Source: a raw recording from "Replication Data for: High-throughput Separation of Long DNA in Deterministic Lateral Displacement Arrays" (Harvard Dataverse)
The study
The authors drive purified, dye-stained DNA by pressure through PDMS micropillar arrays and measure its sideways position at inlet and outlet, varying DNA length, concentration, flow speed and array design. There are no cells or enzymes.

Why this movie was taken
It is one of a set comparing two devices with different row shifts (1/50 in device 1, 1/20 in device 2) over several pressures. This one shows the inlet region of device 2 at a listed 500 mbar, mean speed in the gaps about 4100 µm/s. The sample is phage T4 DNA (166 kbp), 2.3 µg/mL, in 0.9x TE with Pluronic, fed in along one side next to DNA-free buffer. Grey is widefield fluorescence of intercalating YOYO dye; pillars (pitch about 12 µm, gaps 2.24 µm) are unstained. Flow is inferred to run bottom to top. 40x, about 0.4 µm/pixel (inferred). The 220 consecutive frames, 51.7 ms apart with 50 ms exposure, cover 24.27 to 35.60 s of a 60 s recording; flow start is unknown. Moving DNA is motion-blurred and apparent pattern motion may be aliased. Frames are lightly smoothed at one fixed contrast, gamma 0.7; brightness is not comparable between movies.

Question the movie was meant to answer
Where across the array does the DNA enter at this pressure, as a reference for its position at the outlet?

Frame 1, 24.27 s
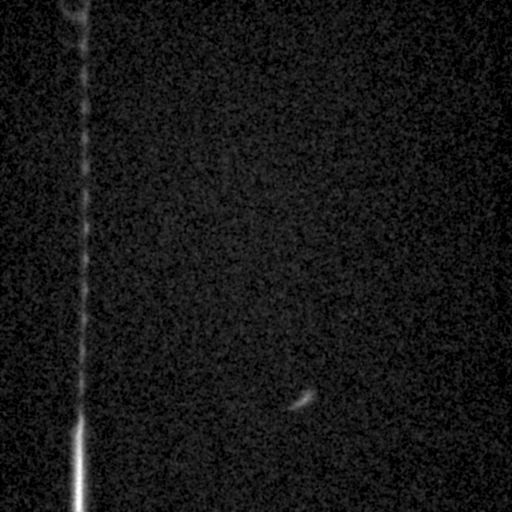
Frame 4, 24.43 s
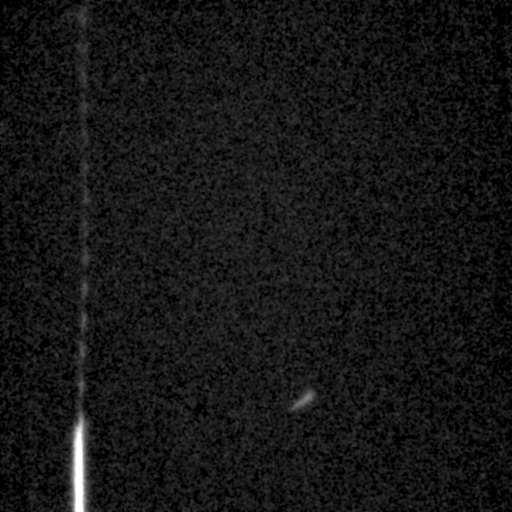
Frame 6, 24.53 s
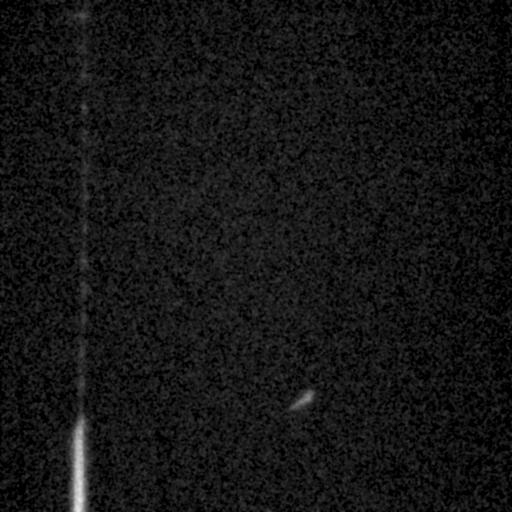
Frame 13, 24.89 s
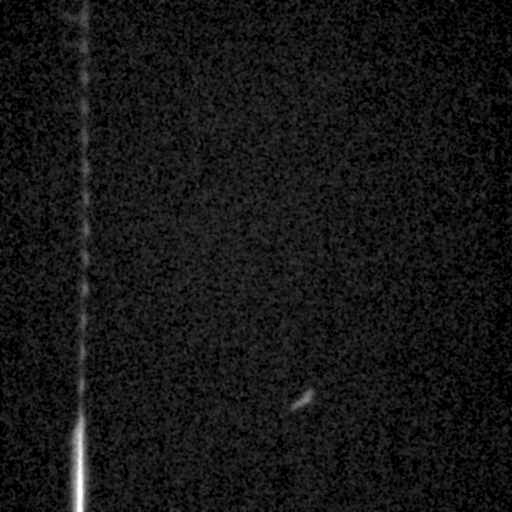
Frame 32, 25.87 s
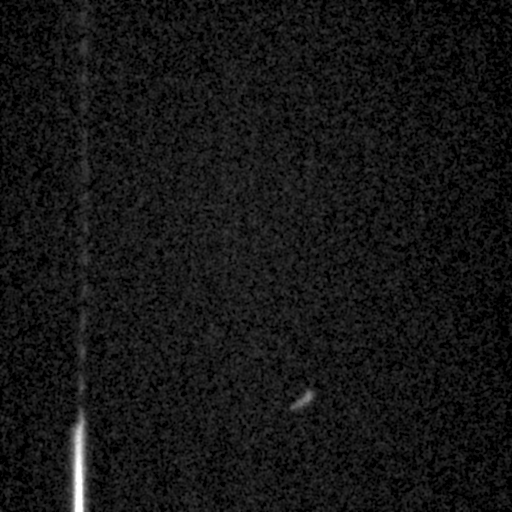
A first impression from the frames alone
The stream bends and then runs straight, which does not match a constant 1/20 column lean. Seen: the stream shifts about 2-3 µm toward the buffer over the first half of the visible rows, then runs straight or slightly back. The feed band upstream looks close to parallel with the field edge, so a large camera tilt is not obvious. Known: a 1/20 row shift at about 12 µm pitch moves each gap about 0.6 µm per row, or roughly 7 µm over a dozen rows, and DNA that keeps its column must follow its gaps. Inference: the whole path is much less inclined than the nominal lean, and the bend is not expected from one fixed tilt. My earlier statement that most DNA kept its two columns therefore needs checking. Possible causes are a gentler true lean (an overall path nearer the 1/50 design), a transition region in the first rows, pressure-driven side flow at the entrance, a small camera rotation combined with motion across the gap, or DNA already leaving its column. This matters because the inlet reference is best counted in columns. The shifts were read by eye from downsampled frames.

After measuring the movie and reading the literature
Bent DNA stream marks unshifted entrance rows
The DNA stream bends because the pillar columns it enters are slightly squeezed together and, for roughly the first ten rows, are not staggered; the stagger starts only near the top of the view, where some DNA begins slipping past the pillars instead of following them.

Long DNA is sorted here only if it is bumped by pillars whose rows are progressively offset. The first reader saw the DNA stream bend near the entrance and noted that it does not match a constant 1/20 offset. The bend is real: over 220 frames the stream moves 4.0 px (1.6 um) toward the buffer and then 2.9 px back, with bootstrap errors below 0.1 px, block agreement and no drift. The wrong part is the premise that the offset applies to all visible rows.

The pillars can be seen in the average image, so columns were traced directly. For about nine to ten rows the columns show no net shift; then they step about 1.2 px per row, about 1/20 of a pitch relative to the wall. The change is present in 14 of 14 measured columns and in all four quarters of the movie, although the exact row scatters between single columns. Device 1 has the same plan with far cleaner pillars: 16 of 16 columns turn after ten straight rows, to about 1/47, near its 1/50 design. A designed straight entrance is inferred; the drawing is in a supplement I could not read, and the text read does not mention it.

A second feature bends the stream inside the straight rows. The columns converge from about 29 to 28 px, with left and right leaning oppositely, which no single rotation gives. The necks of the stream follow the interpolated gap centre within 0.7 px. The wide beads do so less well: they sit 1-2 px to the buffer side and begin to return two to three rows before the shift, a residual below 1 um that I leave unexplained. Device 1 shows no convergence. Design, moulding, pressure and optics were not separable with one pressure and no calibration grid.

At the top, the gaps step toward the buffer and the stream does not: bead minus gap centre runs -0.3, -2.0, -3.9, -4.9 px. Light beyond the neighbouring pillar rises there, as a faint loop around it. I infer the first zigzag step, which fits the paper's statement that device 2 does not displace T4 even at 170 um/s. It is a time-averaged signal in one movie; a quarter to under a half of single frames show it above noise, and individual molecules were not followed.

So most DNA keeps its entry gap through the straight rows and part of it begins to leave once the shift starts. The inlet reference is best taken in the straight rows and counted in columns. This is ordinary device geometry with known transport behaviour, useful for reading this dataset but not a new phenomenon.

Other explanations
Camera rotation: rejected; slopes in rows 6-12 run from -0.030 to +0.046 across the field. Under 5%.
A gentler constant lean near 1/50: rejected; shift is near zero and then 1/20, and device 1 is measured at 1/47. Under 5%.
Optical distortion causing the fan-in: not excluded, about 15%; pitch shrinks sideways but not lengthwise, and feed walls beside the fan slope mostly 0 to +0.026 (one noisy edge -0.029) against -0.03 to +0.046 in the array. It would not by itself make the abrupt lean change.
PDMS deformation by pressure, moulding, or a designed taper for the fan-in: together about 85% of that part, not separable at one pressure.
Side flow or lateral pressure at the entrance: may explain the bead offset and early return (under 1 um), about 20% as a contributor.
DNA leaving its column in the first rows: no loop or clear rise before the top four bands; a small leak within the 0.005 plateau is not excluded, about 10%.

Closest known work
PMC9611613 (opened, nearest): same devices and DNA, reports no displacement in device 2 at high speed; differs by giving no row-by-row inlet path. What is left is only a local description: where the shift starts and where the stream leaves its gap.
PMC11506467 (opened, passages): DLD side-wall correction for cells; edges disturb streamlines; not entrance rows or DNA.
PMC6915452 (listing only): DLD segments of varying tilt; particles.
PMC5827740 (listing only): viscoelastic fluids change DLD critical size.
Straight rows before a shifted array and zigzag of stretched DNA are ordinary device knowledge (background knowledge, and Chen et al. as cited in the source).

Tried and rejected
Automated template search locked onto half a pitch, discarded for a seeded search. Polynomial gap centre overshot the last rows and smoothed the kink. Device 1 stream-edge tracing jumped columns, not used. Device 1 slopes from two starting rows superseded by row-by-row fits. Can processing produce it? Averaging 220 frames gives time-mean paths, not molecules, and 50 ms exposure blurs moving DNA, but quarters and blocks repeat the result; 1 px smoothing is far below 28 px pitch; gamma was undone; no repeated frames; 0.05% saturated pixels; widefield projection and glare can shift beads by a fraction of a pixel to perhaps 1-2 px, so the bead offset is not interpreted. The 11 s excerpt cannot show slow changes.

